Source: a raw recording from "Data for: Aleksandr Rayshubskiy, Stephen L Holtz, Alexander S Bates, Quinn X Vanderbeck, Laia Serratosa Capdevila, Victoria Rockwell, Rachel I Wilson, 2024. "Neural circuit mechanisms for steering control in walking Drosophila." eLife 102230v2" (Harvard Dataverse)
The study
The paper concerns steering control in walking Drosophila. This deposit holds 177 two-photon trials of the central complex, from four experimental and four control flies.

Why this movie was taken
It is one trial of that collection (experimental fly 19, trial 26), apparently made to compare pump puffs in flies with P2X2, an ATP-gated channel, in P-EN1 neurons and in controls lacking the P-EN1 driver. Genotype is inferred from labels: GCaMP6f in E-PG compass neurons. Top: green is channel 1 (inferred GCaMP6f, brighter when calcium rises); magenta is the red detector, source unknown. Bottom: green dF/F of the same field, black-red-yellow-white for 0 to 2.0, relative to each pixel's 20th percentile. Pulses inferred to be puffs occur at 3.2, 13.0, 31.4 and 59.8 s; substance (presumably ATP), dose and site are unrecorded. 250 frames, 0.2421 s each, 0 to 60.5 s. Each frame averages 3 volumes of 16 planes, so depths overlap. Spatially smoothed, no motion correction: brain movement can alter dF/F. Neuropil, orientation and scale are not given; walking is not shown.

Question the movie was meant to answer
How is the green signal distributed across the field over time, and does it change around the logged pulses?

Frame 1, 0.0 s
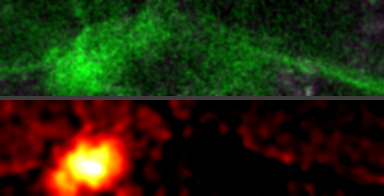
The cells reporting here are probably E-PG compass neurons, carrying the calcium indicator GCaMP6f. In other work, E-PG arbors tile the ellipsoid body as wedges. Local excitation through partner cells, combined with broad inhibition, confines activity to one "bump" whose position tracks the fly's heading. P-EN1 neurons receive E-PG input in the protocerebral bridge and project back to the ellipsoid body shifted by about one wedge, so when turning drives one side harder, they push the bump around. This fly is inferred to carry P2X2 in P-EN1, so a puff, presumably of ATP, should depolarize those cells directly and test whether they can relocate the compass estimate. The first logged pulse comes at 3.2 s.

Before any puff, the network already holds one concentrated bump: calcium is high in a compact patch on one flank of the arched neuropil, with dF/F near the top of its range. The crown and opposite flank are visibly labelled yet sit near or below their own low reference level, as expected if inhibition keeps the other wedges quiet. A single peak fits the ellipsoid body better than the bridge, which usually shows one per side, but the neuropil is unconfirmed and overlapping depths could merge wedges.

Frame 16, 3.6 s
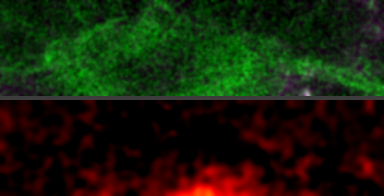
The compass neurons have shifted their activity to a new place around the first logged pulse at 3.2 s. By 3.4 s the original flank had dropped to near its low reference level and a faint rise had begun low between the flanks, extending toward the opposite one; by 3.6 s that new peak is broader and clearer. Raw GCaMP6f brightens at the same site, and the tissue did not measurably shift over these frames, so this is a real redistribution.

Before the pulse, the bump was not steady. It nearly vanished by 1.0–1.2 s, re-formed strongly over the crown and upper flank at 1.5–1.7 s, returned to the flank at 1.9–2.4 s, then weakened again by 2.9 s. The crown visit came with the brain almost still; the brain did move at 1.9–2.2 s, although the flank peak survives correction for it.

P-EN1 depolarization could excite E-PGs at the new site, with inhibition silencing the old one. However, the original bump was already weakening before the pulse, and a turn could also move it. Its route is unresolved, and the new peak may continue beyond the field.

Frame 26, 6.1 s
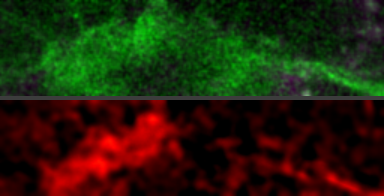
The compass neurons first built a strong bump at the new site, then lost it and became active again on the original flank. Calcium low on the opposite flank climbed to the top of the dF/F range by 4.1 s and stayed there through 4.9 s, while the original flank stayed quiet. The brain did shift slightly at 4.1–4.4 s, but the peak was undiminished at 4.6–4.9 s after it had moved back, which strengthens the case for real relocation. Such a concentrated peak fits local excitation with inhibition elsewhere.

Between 4.9 and 5.3 s that peak collapsed, leaving a weak remnant as calcium rose low on the original flank. Another small brain movement came at 5.3 s, yet the transfer was still there at 5.6 s. By 6.1 s weaker activity stretched up that flank to the crown. The bump may have jumped, or rotated through tissue below the field; the remnant could simply be decaying indicator.

P-EN1 drive after the pulse could explain the surge, and its fading the return, but turning could produce both. The return is not a clean reset, because the activity is now broad and weak.

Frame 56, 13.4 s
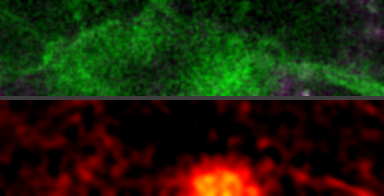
The compass neurons have again moved their activity to the base of the opposite flank just after a logged pulse. Through 12.8 s the bump held the original flank steadily, and at 13.1 s it was still there, with only a trace at the opposite base. By 13.4 s, 0.4 s after the 13.0 s pulse, that flank is near its low reference and a compact, strong peak occupies nearly the same place as after the first pulse. Raw GCaMP6f brightens there too, and the brain barely moved. The whole switch therefore took about a quarter of a second and needed no prior weakening. A repeated destination is what P-EN1 stimulation at a fixed site would produce; in other work, activating P-ENs reliably raises calcium in E-PGs (PMC5440168).

Without a pulse, the network also wandered. It built a strong bump on the original flank by 6.8 s, which spread and weakened until only faint activity centred on the crown at 8.3–9.2 s, and it weakly included the opposite flank at 9.7 s. A stronger bump then filled the original flank up to the crown by 10.4 s and drew back to the lower flank by 11.4 s. Turning may explain this drift, though brain movement distorts the frames at 7.3, 8.5 and 9.7–10.0 s. Spontaneous visits therefore keep coincidence possible.

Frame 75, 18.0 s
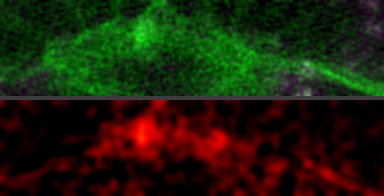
The compass neurons built the relocated bump to full strength, lost most of it, rebuilt it at the same place, and then let weak activity spread back up the arch. At the base of the opposite flank, dF/F reached the top of its range by 14.1 s, about 1.1 s after the pulse, while the crown and original flank stayed low. The first response also peaked about a second after its pulse, so both place and timing now repeat, which makes P-EN1 drive more likely than a chance turn.

The first decline was quick: by 15.3 s only about a quarter of the peak was left. The bump then rebounded to roughly two-thirds by 16.0 s, while a weaker second patch flickered on low on the original flank at 16.0–16.5 s. Residual P-EN1 drive could have re-ignited it, or local excitation could have rebuilt a bump that inhibition had not fully silenced. Activity next broadened up the opposite flank and was faint by 17.3 s. By 18.0 s a weak peak sat at the crown, with a second patch on the upper opposite flank; raw GCaMP6f brightening favours real activity at the crown. The bump may be drifting back over the arch, but a weaker peak re-forming at the crown fits too.

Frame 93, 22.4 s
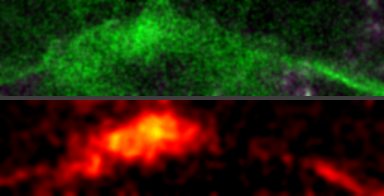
The compass neurons wandered without a logged pulse, then concentrated their activity into one strong bump over the crown and upper original flank. Through 20.2 s activity stayed weak and unsettled: the opposite-flank patch outlasted the crown at 18.7 s, the crown recovered by 19.4 s, and a faint band then ran down the original flank. By 20.9 s a stronger peak sat on the opposite flank, with raw GCaMP6f brighter there. Activity was back at the crown by 21.6 s and had grown strongly by 22.4 s, leaving the opposite flank near its low reference.

These alternations favour an unstable position over one smooth return. Turning could swing the bump, though weak local excitation could also let separate peaks compete; residual P-EN1 drive is less likely this late. The 20.9 s visit, higher than the post-pulse site, shows the opposite flank becomes active spontaneously, somewhat tempering the case for puff-driven relocation. The lateral process brightens too while the brain hardly moves, so it may carry E-PG calcium.

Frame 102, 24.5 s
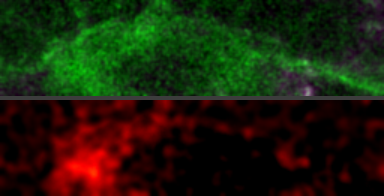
The compass neurons lost their strong bump almost at once, then moved the weight of their activity down the original flank with no pulse logged. Calcium over the crown and upper flank dropped sharply between 22.4 and 22.8 s, roughly as fast as GCaMP6f can unload, so excitation there probably fell abruptly. The brain stayed in place through this drop, so the loss looks real; the lateral process dimmed with it, as it would if it carries the same cells' calcium.

A weak, broad band persisted from the crown down the original flank through 23.3 s. The crown brightened briefly at 23.8–24.1 s, in raw GCaMP6f too, but the band had evened out by 24.3 s. By 24.5 s a moderate peak sat low on the original flank, where raw signal had also risen, and the crown was fading.

This step passed through neighbouring tissue, which fits a bump sliding along the ring, perhaps during a turn. Shifting balance within one broad, weakly driven bump would look similar.

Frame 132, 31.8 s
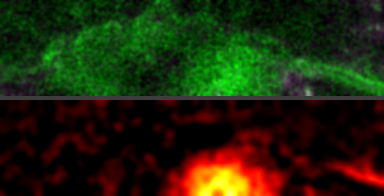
The compass neurons held one bump on the original flank for about six seconds, then moved it to the base of the opposite flank around the third logged pulse. From 24.5 to 31.1 s the bump mostly kept its place, with a weak arm toward the crown, while its strength swung: it peaked near the top of the dF/F range at 27.5 s, fell by more than half by 28.2 s, and rose again at 30.4–30.9 s. A steady position with changing gain fits a stable heading estimate, though walking is not shown.

The bump weakened again just before the 31.4 s pulse, to about half by 31.3 s. At 31.6 s both sites were weakly active, and by 31.8 s, 0.4 s after the pulse, that flank and the crown are near reference and a strong peak fills the same site as after the first two pulses, with raw GCaMP6f clearly brighter there. A spontaneous change may therefore have been under way, but the growth at the opposite base followed the pulse, as it did twice before. Three matching destinations make P-EN1 drive, with inhibition silencing the old site, the likeliest cause. A coincident turn remains possible, and the route is unresolved. The lateral process brightens with almost no displacement, so it may carry E-PG calcium.

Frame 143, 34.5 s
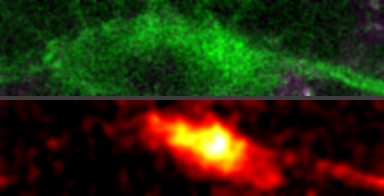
The compass neurons built the relocated bump to full strength, then carried it up the opposite flank toward the crown without first losing it. Calcium at the base reached the top of the dF/F range by 32.3 s, about 0.9 s after the pulse, and its strong area was largest near 32.8 s, so the timing again matches the earlier responses. The bump began to climb by 33.5 s. By 34.0 s it sat midway up the flank, still near the top of the range, and by 34.5 s its leading edge reached the crown while the base faded. Raw GCaMP6f followed the same path.

Passing through neighbouring tissue at high strength is the clearest sign here of a ring-like bump sliding, unlike the collapse after pulse one and the weak, patchy spread after pulse two. Waning P-EN1 drive, turning, or a pull back toward the earlier heading could move it. The brain was almost still throughout, so movement does not explain the path.

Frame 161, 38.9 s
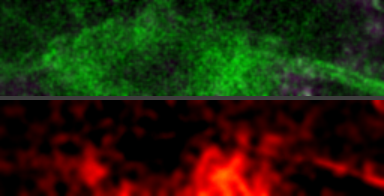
The compass neurons carried their bump on to the crown at full strength, swung it between crown and upper opposite flank, then took it back down to that flank's base without a logged pulse. At 34.7–35.0 s the bump sat on the crown with dF/F still at the top of its range. Its weight returned to the flank by 36.0 s, went crown-ward again at 36.7–36.9 s and came back by 37.4 s, while its peak weakened. The earlier climb therefore did not become a return to the original flank; turning back and forth could cause this wobble.

By 38.1 s a strong peak occupied the base, close to the post-pulse site, with raw GCaMP6f brighter there and the crown near reference. This site is therefore not exclusive to puffs, and the case for P-EN1 drive now rests more on repeated timing than on destination.

By 38.9 s that peak had weakened and a faint patch had appeared low on the original flank, where raw signal also rose. The bump may be rotating through tissue below the field, or a second peak may be competing as inhibition weakens.

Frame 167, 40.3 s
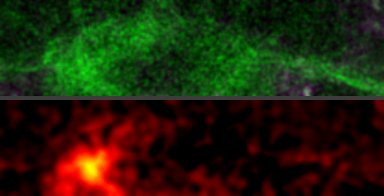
The compass neurons handed their bump from the base of the opposite flank back to the original flank, with no pulse logged. Through 39.4 s the opposite-flank bump weakened and the patch on the original flank stayed faint. At 39.6 s both sites were moderately active. By 39.8 s the original flank held a clear peak and the other site had nearly gone quiet; the new bump then strengthened to about three-quarters of the dF/F range by 40.3 s. Raw GCaMP6f brightened and dimmed at the matching sites.

The crown stayed near reference, so the bump did not slide back over it. The new peak grew in place, which favours a jump, with broad inhibition probably silencing the loser once the balance tipped. Brief coexistence may partly be indicator lag. Rotation through tissue below the field remains possible, because the old peak lay near its lower edge. Either way, abrupt flank-to-flank transfers occur without a logged pulse, so abruptness alone cannot identify a puff response.

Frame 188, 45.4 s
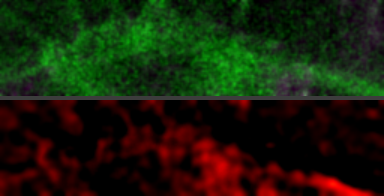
The compass neurons strengthened the bump they had just re-formed until 40.6 s, lost it within half a second, and then spent about four seconds weakly active, without settling on one strong position and with no pulse logged. By 41.3 s calcium on the original flank had fallen to a weak patch, matched by another at the base of the opposite flank. The handover at 40 s was therefore short-lived, and inhibition did not keep the losing site silent for long.

By 42.0 s activity was faint and diffuse. It then appeared weakly at the crown and low on the original flank at 42.8 s, and near the crown again at 44.7 s. By 45.4 s a weak peak sat on the opposite flank, where raw GCaMP6f was also brighter.

Weaker excitation across the ring could explain this; in other work, bump amplitude varies with how fast the fly turns (PMC5440168), so a fly turning little could look like this. Fast rotation blurred by frame averaging could also flatten the peak. The brain moved at 43.7 and 45.2–45.4 s, when the lateral process streaks, so the faint patterns in those frames are uncertain.

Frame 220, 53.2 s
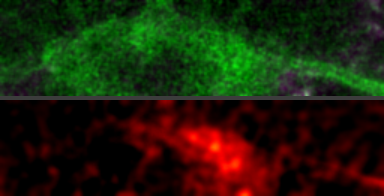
The compass neurons gathered their weak activity into a full-strength bump at the base of the opposite flank, about 15 s after the last logged pulse. The bump grew from mid-flank at 45.9 s and reached the top of the dF/F range at 46.4 s, with raw GCaMP6f clearly brighter and the crown and original flank near reference. The brain moved at 46.4 s and may have sharpened that peak, but strong activity on either side of it shows a real bump. Local excitation can thus sharpen a bump at the post-pulse site to nearly comparable strength without a puff, though it stayed at full strength only briefly. Neither location nor amplitude now identifies P-EN1 drive, leaving the repeated timing as the main evidence.

The bump flickered in place through 48.1 s with a second patch appearing low on the original flank, and by 49.3 s only weak patches remained on both flanks. It re-formed moderately on the opposite flank at 49.6–50.1 s, moved up to the crown and upper flank by 50.5–51.3 s, returned midway down the flank at 51.5–52.5 s and climbed toward the crown again by 53.2 s. Turning back and forth could cause this wobble, as could weak anchoring of the bump; the step at 51.5 s coincides with brain movement, so its abruptness is uncertain.

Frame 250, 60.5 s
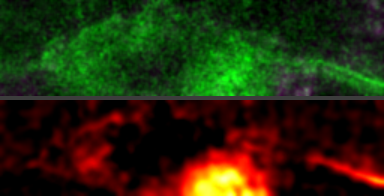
The compass neurons built a strong bump just after the fourth pulse, again at the base of the opposite flank. From 59.5 to 60.0 s they held only weak activity over the crown and upper opposite flank, with the base near reference. By 60.3 s the base was strongly active, and by 60.5 s, 0.7 s after the pulse, it was near the top of its dF/F range, the crown was near reference, and raw GCaMP6f was strikingly brighter there. A faint second patch also appeared low on the original flank. P-EN1 drive can therefore probably build a strong bump from a weak one at another place, not only displace a bump from the original flank, with local excitation amplifying it.

Beforehand the bump wobbled at moderate strength, centring on the crown at 55.6 s, the upper opposite flank at 56.9 s and the two together at 57.6 s, then faded, with a brief weak visit to the lower opposite flank at 58.6–58.8 s.

Four pulses out of four brought the same destination within about a second, which makes chance turns unlikely as the whole explanation, despite unprompted visits there. The brain moved only slightly, so movement cannot explain the bump; a startle turn is not excluded without walking data. The lateral process brightens as well, and may carry E-PG calcium. The movie ends before this bump's fate is visible.

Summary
E-PG compass neurons probably hold the fly's heading estimate as one calcium bump, sustained by local excitation and confined by broad inhibition. P-EN1 neurons normally shift it during turns. Here the bump began on one flank of the arch (0.0 s). After each logged pulse (3.2, 13.0, 31.4 and 59.8 s), strong activity appeared at the base of the opposite flank, starting within about half a second. The first three responses peaked about a second after the pulse, and the fourth was near the top of the dF/F range by 0.7 s.

Their aftermaths differed. The first bump collapsed by 5.3 s, with activity returning to the original flank. The second fell by 15.3 s, rebounded at 16.0 s and then spread weakly up the arch. The third moved up to the crown at full strength by 35.0 s. The fourth had no time to resolve.

Without a pulse, the network also wandered. It held the original flank from 24.5 to 31.1 s with changing strength, reached the post-pulse site at 38.1 s and peaked there at 46.4 s, switched flanks near 39.8 s, and weakened from 41 to 45 s.

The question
The movie answers this largely. GCaMP6f signal outlines the whole arch, but strong dF/F usually occupies one patch at a time, alternating among the flanks and crown with weak, diffuse intervals. It does change around the pulses: the frames at 3.6, 13.4, 31.8 and 60.5 s all show activity at the opposite flank's base, in raw signal too. The brain stayed nearly still during the second, third and fourth responses and during the onset of the first, so movement does not explain them. At 13.1 s the bump still sat on the original flank; before the third pulse it had already begun to weaken.

Cause is less certain. The same site was active without a pulse at 38.1 and 46.4 s. Four matching responses favour P-EN1 drive. In another trial of this fly, both pulses were followed by activity at the same place, while two control recordings, with 15 pulses between them, showed no consistent pulse-locked rise. A trial of this fly without pulses also visited the site, so walking data and matched puffs across more controls are still needed.

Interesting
1. The pulses gave one destination whether the prior bump was clear on the original flank (13.1 s) or weak over the crown and upper opposite flank (59.8 s). Stimulated P-EN1 cells may set a position rather than add a fixed shift. My confidence is moderate to low, because only one pulse found activity away from the original flank. Puffing at varied starting headings, and at another site, would separate these.

2. The bump seemed to move in two ways: through neighbouring tissue (33.5–35.0 s), and by transfer between flanks with brief coexistence (39.6–39.8 s, and around the pulse at 31.6 s). The ring may support both sliding and competition. My confidence is moderate for the slide and low for the jump, since the route below the field is hidden. Faster imaging of the whole ring with walking records would test it.

3. The lateral process brightened after all four pulses, most after the first, and mostly while the brain was still. It rose with opposite-flank activity, and the process on the other side brightened with the crown bump at 34.7–35.0 s. E-PG neurites reach the gall, and P-EN activation raises E-PG calcium there (PMC5440168), so these processes may carry the bump's signal outward. My confidence is low to moderate, because dim background near that flank brightened too and several unprompted streaks (7.3, 8.5, 45.2 s) coincide with brain movement. Motion correction using a calcium-insensitive marker, plus vehicle puffs, would decide.

